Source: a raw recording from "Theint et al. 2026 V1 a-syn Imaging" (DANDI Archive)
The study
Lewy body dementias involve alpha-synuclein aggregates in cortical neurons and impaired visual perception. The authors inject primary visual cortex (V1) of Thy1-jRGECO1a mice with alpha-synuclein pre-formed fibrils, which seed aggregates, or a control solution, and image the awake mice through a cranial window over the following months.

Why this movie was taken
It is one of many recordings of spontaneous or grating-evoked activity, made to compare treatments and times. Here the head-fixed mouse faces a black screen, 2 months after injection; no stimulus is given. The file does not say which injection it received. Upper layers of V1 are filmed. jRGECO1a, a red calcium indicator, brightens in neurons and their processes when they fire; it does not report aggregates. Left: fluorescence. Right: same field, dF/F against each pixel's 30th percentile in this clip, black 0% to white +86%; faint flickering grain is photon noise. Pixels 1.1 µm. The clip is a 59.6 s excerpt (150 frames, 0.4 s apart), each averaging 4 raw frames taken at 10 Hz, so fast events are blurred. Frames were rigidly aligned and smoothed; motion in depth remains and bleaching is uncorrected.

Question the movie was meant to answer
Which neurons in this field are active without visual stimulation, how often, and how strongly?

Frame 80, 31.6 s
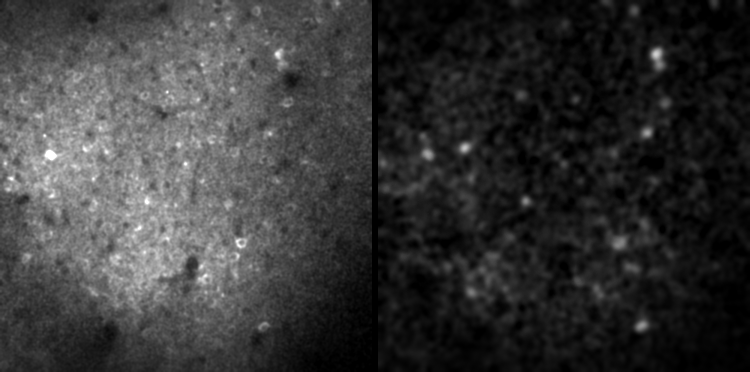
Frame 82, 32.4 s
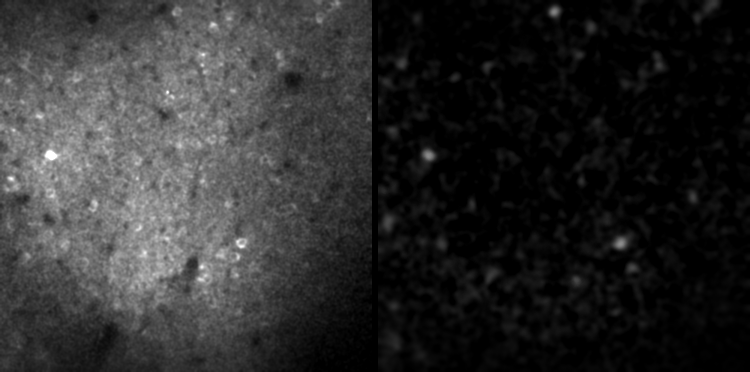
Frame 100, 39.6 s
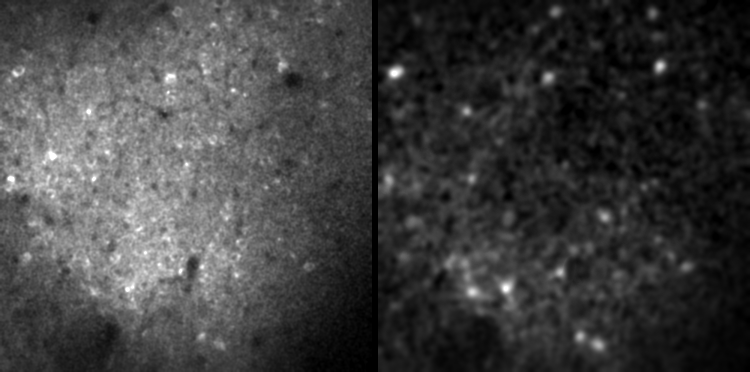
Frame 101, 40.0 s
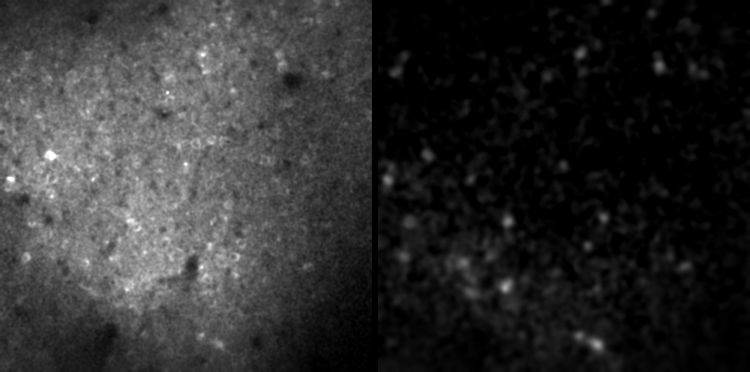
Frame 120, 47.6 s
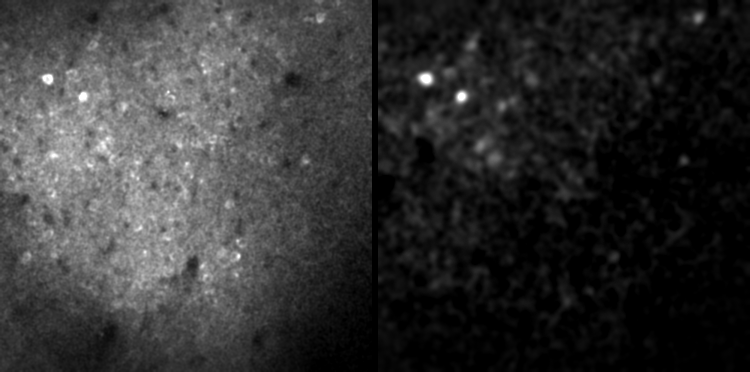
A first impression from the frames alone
Distant neurons repeatedly fire in the same moments, possibly a small recurring ensemble. Seen: from about 31 s, most strong events of the upper-vessel soma fall within a frame or so of a rise in the long-active soma, on the opposite side of the field: 31.6, 33.6, 43.2-43.6, 52.4 and 54.4 s. At 49.2 s the long-active soma is only faintly raised. A soma near the long-active cell is also bright at 31.6 and 52.4 s, and it or an adjacent cell at 34.0 s. The relation is asymmetric, because the long-active soma fires without the vessel cell at 14-18, 25.2 and 56.0 s. The earlier notes paired the long-active cell only with its edge neighbour. Known: cortical cells can reactivate as ensembles without stimulation. Inference: shared long-range or thalamic input, or a recurring subnetwork. Chance overlap is possible because the long-active cell fires often and some events fall in broad surges.

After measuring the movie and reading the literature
Distant neurons flash together, as cortex commonly does
A neuron in mouse visual cortex flashed strongly six times in darkness, and at all six a frequently active neuron about 0.27 mm away was also raised, but 143 of 4,930 distant pairs in the same field are more tightly correlated, so this looks like ordinary loose group activity.

Tests that the ensemble claim most needs cannot be run here: 10 Hz deconvolution, the full 300 s, behaviour, and the same cells in another session, whose fields did not register. Some tests that could be run went against it.

The observation itself is in the pixels. The neuron beside the upper vessel has six strong transients between 31.6 and 54.4 s. In 6 of 6 the long-active neuron, 274 µm away, is raised within 0.4 s. At 49.2 s, called only faintly raised, it does climb from baseline; at 43.2 s it rises one frame later. The third soma joins 3 of 6.

Against a special ensemble: the long-active cell is up in 59% of such windows, so six of six has p=0.04 before allowing for the choice of pair and period. The third cell's 3 of 6 is p=0.17. Stricter thresholds give p 0.09-0.14, onset times match at chance (2 of 9), the first half of the clip shows nothing (p=0.24), and the right panel gives p=0.05. Removing structural components, which may reflect depth motion or state, drops the correlation to 0.07-0.17, though it also removes half the long-active cell's signal. The third cell and the long-active cell are uncorrelated, so this is not a closed trio.

For real coupling: circular shifts give p 0.007-0.015 from fluorescence, rises coincide (p 0.007), neuropil regression leaves the correlation intact, and no single event carries it.

The rest of the field decides. After removing the population mean, 209 of 4,930 distant pairs exceed r=0.3, against about 65 expected; 143 pairs are tighter than the noticed one. Partner-up-at-nearly-every-event occurs in 18 of 2,342 driver-partner pairs, against 7.3 by chance. Pair structure repeats weakly between halves here and in 4 of 5 other movies, with a null that redoes the regression. Weak recurring coactivity therefore exists, and this pair is an unremarkable candidate member.

Rigid alignment, averaging and the 60 s excerpt cannot create the transients, but averaging hides their order and the excerpt limits the sample to six events. Depth motion is not fully excluded for the long-active cell, which is also partly clipped.

Seen: coincidence, and an excess of correlated pairs. Untested: shared input, behavioural state, recurrent wiring, and any effect of alpha-synuclein, since treatment is not given. The nearest paper opened, PMC8376248, already describes spontaneous ensembles in awake mouse V1 using shifted-trace tests; only this instance is left as new. The source preprint could not be read. The finding is real as described, and ordinary.

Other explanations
1. Chance overlap with a cell that is up in 59% of windows, picked post hoc: about 20% for LA-V. For: p 0.09-0.14 at stricter thresholds, onset matching at chance, nothing in the first half, V only 5th-6th of 97 among LA's partners, about 7 of 18 event-follower pairs expected by chance. Against: shift p 0.007-0.015 (left panel), coincident rises p 0.007.
2. Shared brain state or slight depth motion as the sole cause of LA-V: about 10%. For: removing three structural components cuts LA-V to 0.07 (p=0.30), or 0.17 (p=0.066) with regions around all three cells excluded. Against: these components remove half of LA's own variance and may contain real activity; neuropil regression leaves LA-V intact; V-N1 stays at 0.30, p 0.007 throughout; residual shifts at V events are at most 0.3 px; vessel brightness correlates 0.11 with V.
3. Clipping, averaging or splicing artefact: under 2%. Somata are 274 µm apart and no frames are duplicated. Averaging blurs order and can merge events up to 0.4 s apart, but cannot create V's transients.
4. Fibril effect: not testable; treatment is not given.

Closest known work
Nearest, opened in passages: PMC8376248, Long-term stability of cortical ensembles, eLife 2021. Same: awake mouse V1 layer 2/3, spontaneous activity, two-photon, coactive groups tested against circularly shifted traces. Differs: GCaMP6, blue screen, 5 min sessions, cells tracked for weeks. What is left as new here: only the instance, one pair plus a loosely joined third cell in a 60 s clip with jRGECO1a.
PMC8643497 (passages): striatal fibril seeding, pairwise correlations in awake S1 against circular shifts; no group difference when stationary, higher during whisking. Differs: S1, 9 months, behaviour recorded.
PMC10156782 (passages): synchronised cell assemblies as avalanches in awake mice, including ongoing frontal activity with jRGECO1a or GCaMP7s. Differs: scaling analysis, no named recurring pair.
PMC4338011 (opening only): spontaneous pair correlations in mouse V1, awake and anaesthetised.

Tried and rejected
Shift tests on the whole clip and halves; event, onset and derivative coincidence; dropping each event; removal of global median, population mean, neuropil and structural components; ranking among all pairs. V-triggered search over 188 far ROIs: 19 with p<=0.05 (about 9 expected), one at the floor; no clear larger group. Lead-lag peaks at zero for LA-V and V-N1; order unreadable at 0.4 s. A field-wide event-follower scan and stricter split-half nulls were added on review; they withdrew my earlier claim that split-half repeat holds in all five other movies: in 16235886 it does not. Matching cells across sessions failed. Cannot be run here: 10 Hz deconvolution, full 300 s recording, behaviour, the same cells during gratings.

